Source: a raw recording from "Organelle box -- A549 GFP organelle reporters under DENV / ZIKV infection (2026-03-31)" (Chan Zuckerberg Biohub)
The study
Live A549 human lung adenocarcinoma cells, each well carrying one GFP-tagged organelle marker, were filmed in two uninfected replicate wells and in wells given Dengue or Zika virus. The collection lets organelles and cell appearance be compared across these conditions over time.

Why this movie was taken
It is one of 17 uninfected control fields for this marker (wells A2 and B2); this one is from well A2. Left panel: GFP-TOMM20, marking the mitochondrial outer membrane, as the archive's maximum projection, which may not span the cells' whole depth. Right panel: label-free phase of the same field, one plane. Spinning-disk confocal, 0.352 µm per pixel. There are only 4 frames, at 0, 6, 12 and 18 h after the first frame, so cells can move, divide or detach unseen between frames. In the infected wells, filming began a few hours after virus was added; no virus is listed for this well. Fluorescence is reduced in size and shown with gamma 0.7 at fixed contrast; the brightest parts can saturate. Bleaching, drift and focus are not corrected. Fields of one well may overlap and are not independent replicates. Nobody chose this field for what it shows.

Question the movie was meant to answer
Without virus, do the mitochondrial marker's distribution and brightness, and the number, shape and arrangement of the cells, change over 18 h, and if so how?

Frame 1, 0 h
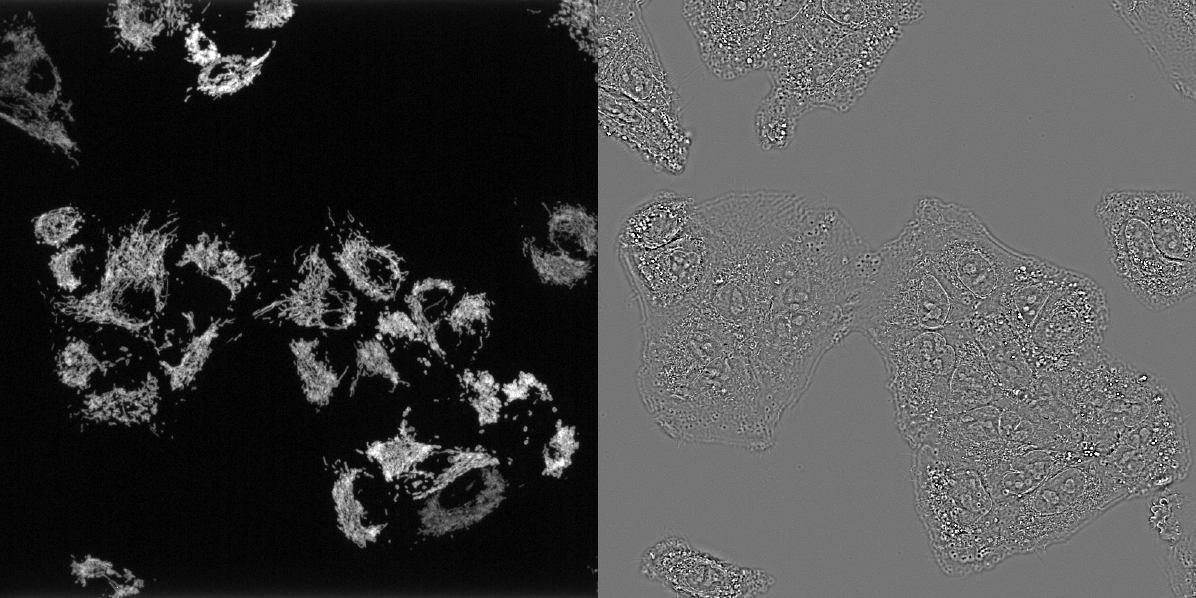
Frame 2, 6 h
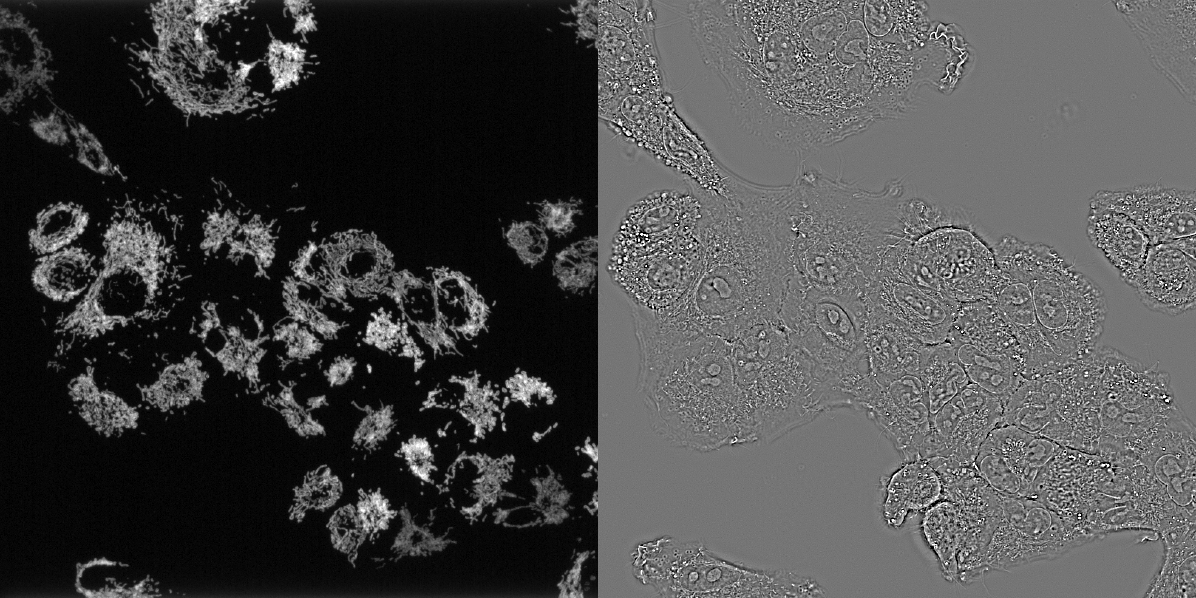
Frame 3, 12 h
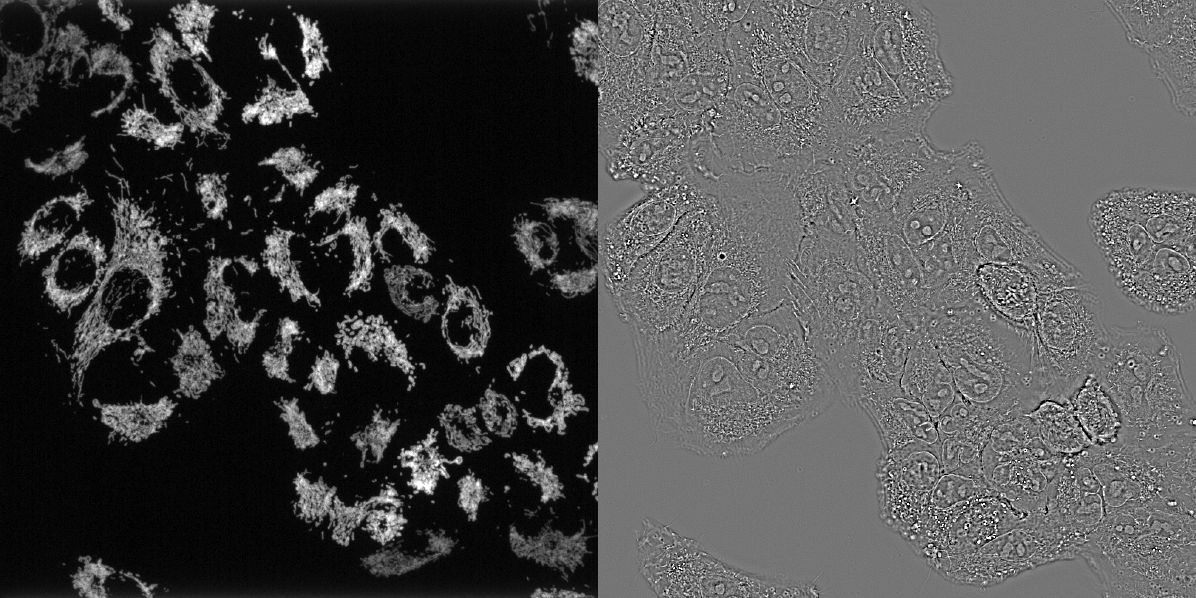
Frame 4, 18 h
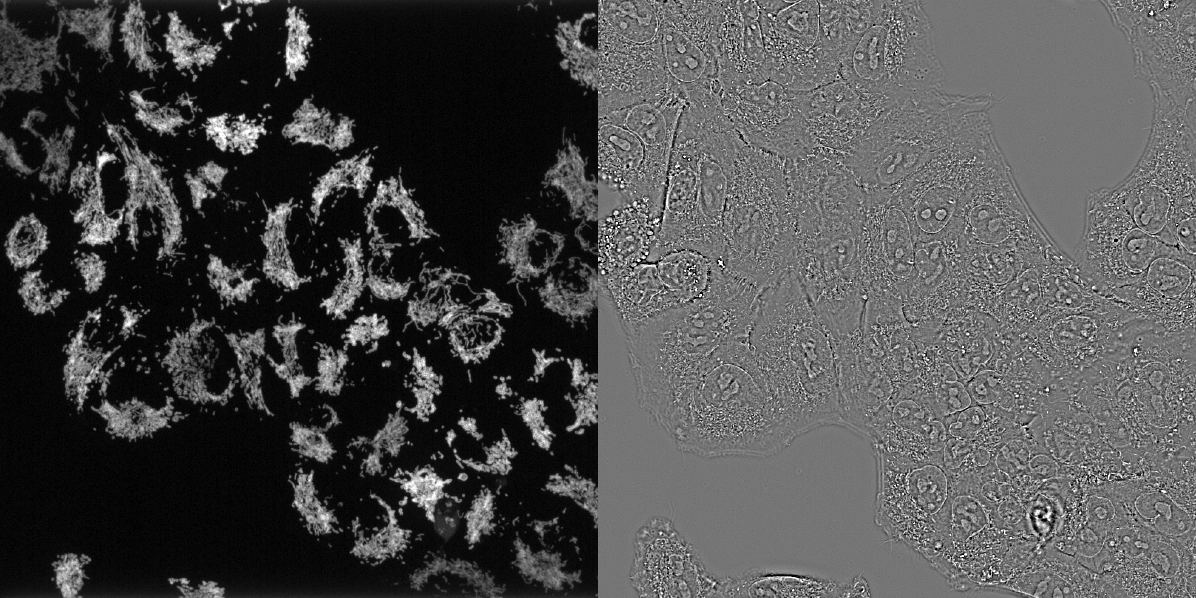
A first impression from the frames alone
A long, straight, refractile cell boundary forms where separate groups met, and elongated cells lie along it. At 18 h one cell boundary is unusually long, straight and strongly refractile. It lies near the place where a notch with refractile edges separated the upper cells from the granular left-hand cells at 12 h. The two narrow nuclei and stretched mitochondrial networks beside it run roughly parallel. The notes do not explain this boundary. Inference: it may be a collision seam where two fronts met and one edge was pushed up or overlapped its neighbour, or a junction under tension, and the nearby cells and mitochondria aligned to it. A simple thick edge of one cell is also possible.

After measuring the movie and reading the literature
Straight border where two cell groups met
In one uninfected field of lung cancer cells, a single cell border at 18 h is about 44 µm long and almost straight, lying roughly where a dim group and a bright group of cells had come together; five other colony meetings checked did not leave so clear a line, so the cause is open.

What could not be tested comes first. Tracking through the 6 h gaps, cell height, overlap, adhesion and tension are all out of reach here, and two checks went against a strong seam claim: only 1 of 6 colony contacts left such a line, and the GFP step does not locate the line exactly.

What is seen is one border in one frame. At 18 h it is 44 µm long with 0.36 µm rms deviation from straight, a dark groove with a bright rim. Frame repetition, focus loss and saturation do not explain it. Gamma display alters brightness ratios, but I reversed the gamma before comparing cells. The single phase plane is high-pass in appearance, so groove and rim could exaggerate a small height step; the maximum GFP projection cannot show overlap, and reduced size limits detail to about one pixel. None of these would create a straight line in one place.

The line lies where a dim and a bright cell group came together. They were apart at 0 h, touched at a tip at 6 h, and were joined at 12 h. The dim group stays at about half the GFP level of the colony it approached. The step across the line, log2 -0.87, exceeds 600 of 600 random lines in the frame, but 3% of lines placed nearby match it, and a 15° turn gives a larger step. I infer that it is the contact of the two groups, at about 60%.

The original reading named the wrong place: the notch is still open at 18 h, to the left. The relevant margin is the dim group's right flank, already a nearly straight free edge at 6 h, though at another angle.

Alignment is local. Two of two right-hand nuclei lie within about 12° of the line; zero of two left-hand nuclei do. Mitochondria align within about 10 µm. Only 1 of 14 sides of other straight borders matches this order, but the best angle at a random place often reaches similar values. Whether the border aligned the cells, or long cells made the border, is untested.

Straight borders are ordinary here at shorter lengths, and one spindle cell's side in a Zika-well field equals this one at 110 pixels. A thick-sided narrow cell is therefore a real rival.

The record is silent. The nearest paper opened, PMC9276766, reports straight, unmixed boundaries after collision of same-type sheets at millimetre scale. What remains new is a single small example, of low interest.

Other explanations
1) Simple thick edge of a narrow cell, perhaps contracting or entering mitosis, unrelated to the meeting (about 30%). For: the narrow nucleus by the line is granular without clear nucleoli (by eye); a spindle cell in ZIKV_1 frame 1 has an equally straight edge with no seam seen; most contacts make no such line. Against: in the upper third there is almost no GFP just to the right, and the bright rim is on the other side. It can also act together with the seam.
2) Tense junction or actomyosin cable (about 25%, as an added feature). For: straightness, taut free flank at 6 h. Not testable here: no actin or myosin label, no recoil test.
3) Overlap of one edge by the other (about 20%, as an added feature). Not testable: one phase plane and a maximum projection. GFP is low at the groove (minimum 7-11), which shows no mitochondria there but does not exclude overlapping thin lamellae.
4) Fibre, debris or processing artefact (under 3%). Against: it ends at other cells, sits between different cells, and looks like other borders.

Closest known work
PMC9276766 (opened by passages): colliding epithelial monolayers of one cell type, dye-marked, do not mix, and equal tissues form a straight boundary at the midline. Same: a straight border between two groups of one cell line after they meet. Differs: millimetre tissues over 2-3 days, not one 44 µm border of a few A549 cells; the passages read do not describe a refractile line. What is left as new is only this small, single example.
PMC5537356 (abstract only): high heterotypic tension separates embryonic tissues. PMC12951602 and PMC6302072 (abstracts only): actomyosin cables at linear interfaces in Drosophila. PMC6469929 (abstract only): fusing fronts in dorsal closure. All differ in tissue and have markers that this movie lacks.

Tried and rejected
Closure of the notch into the line: rejected, the notch is still open beside it. Uniqueness: rejected at 60-80 px and tied at 110 px. Brightness step as an exact locator of the interface: rejected by shifting, rotating and local random lines. Seams as a general result of colony meeting: not supported, 1 of 6. Organisation of the wider sheet: rejected, alignment fades beyond about 10 µm and the left nuclei are oblique. Alignment as mere edge confinement: not supported by 14 sides of other borders, though these differ in kind. One script failed for a missing library.

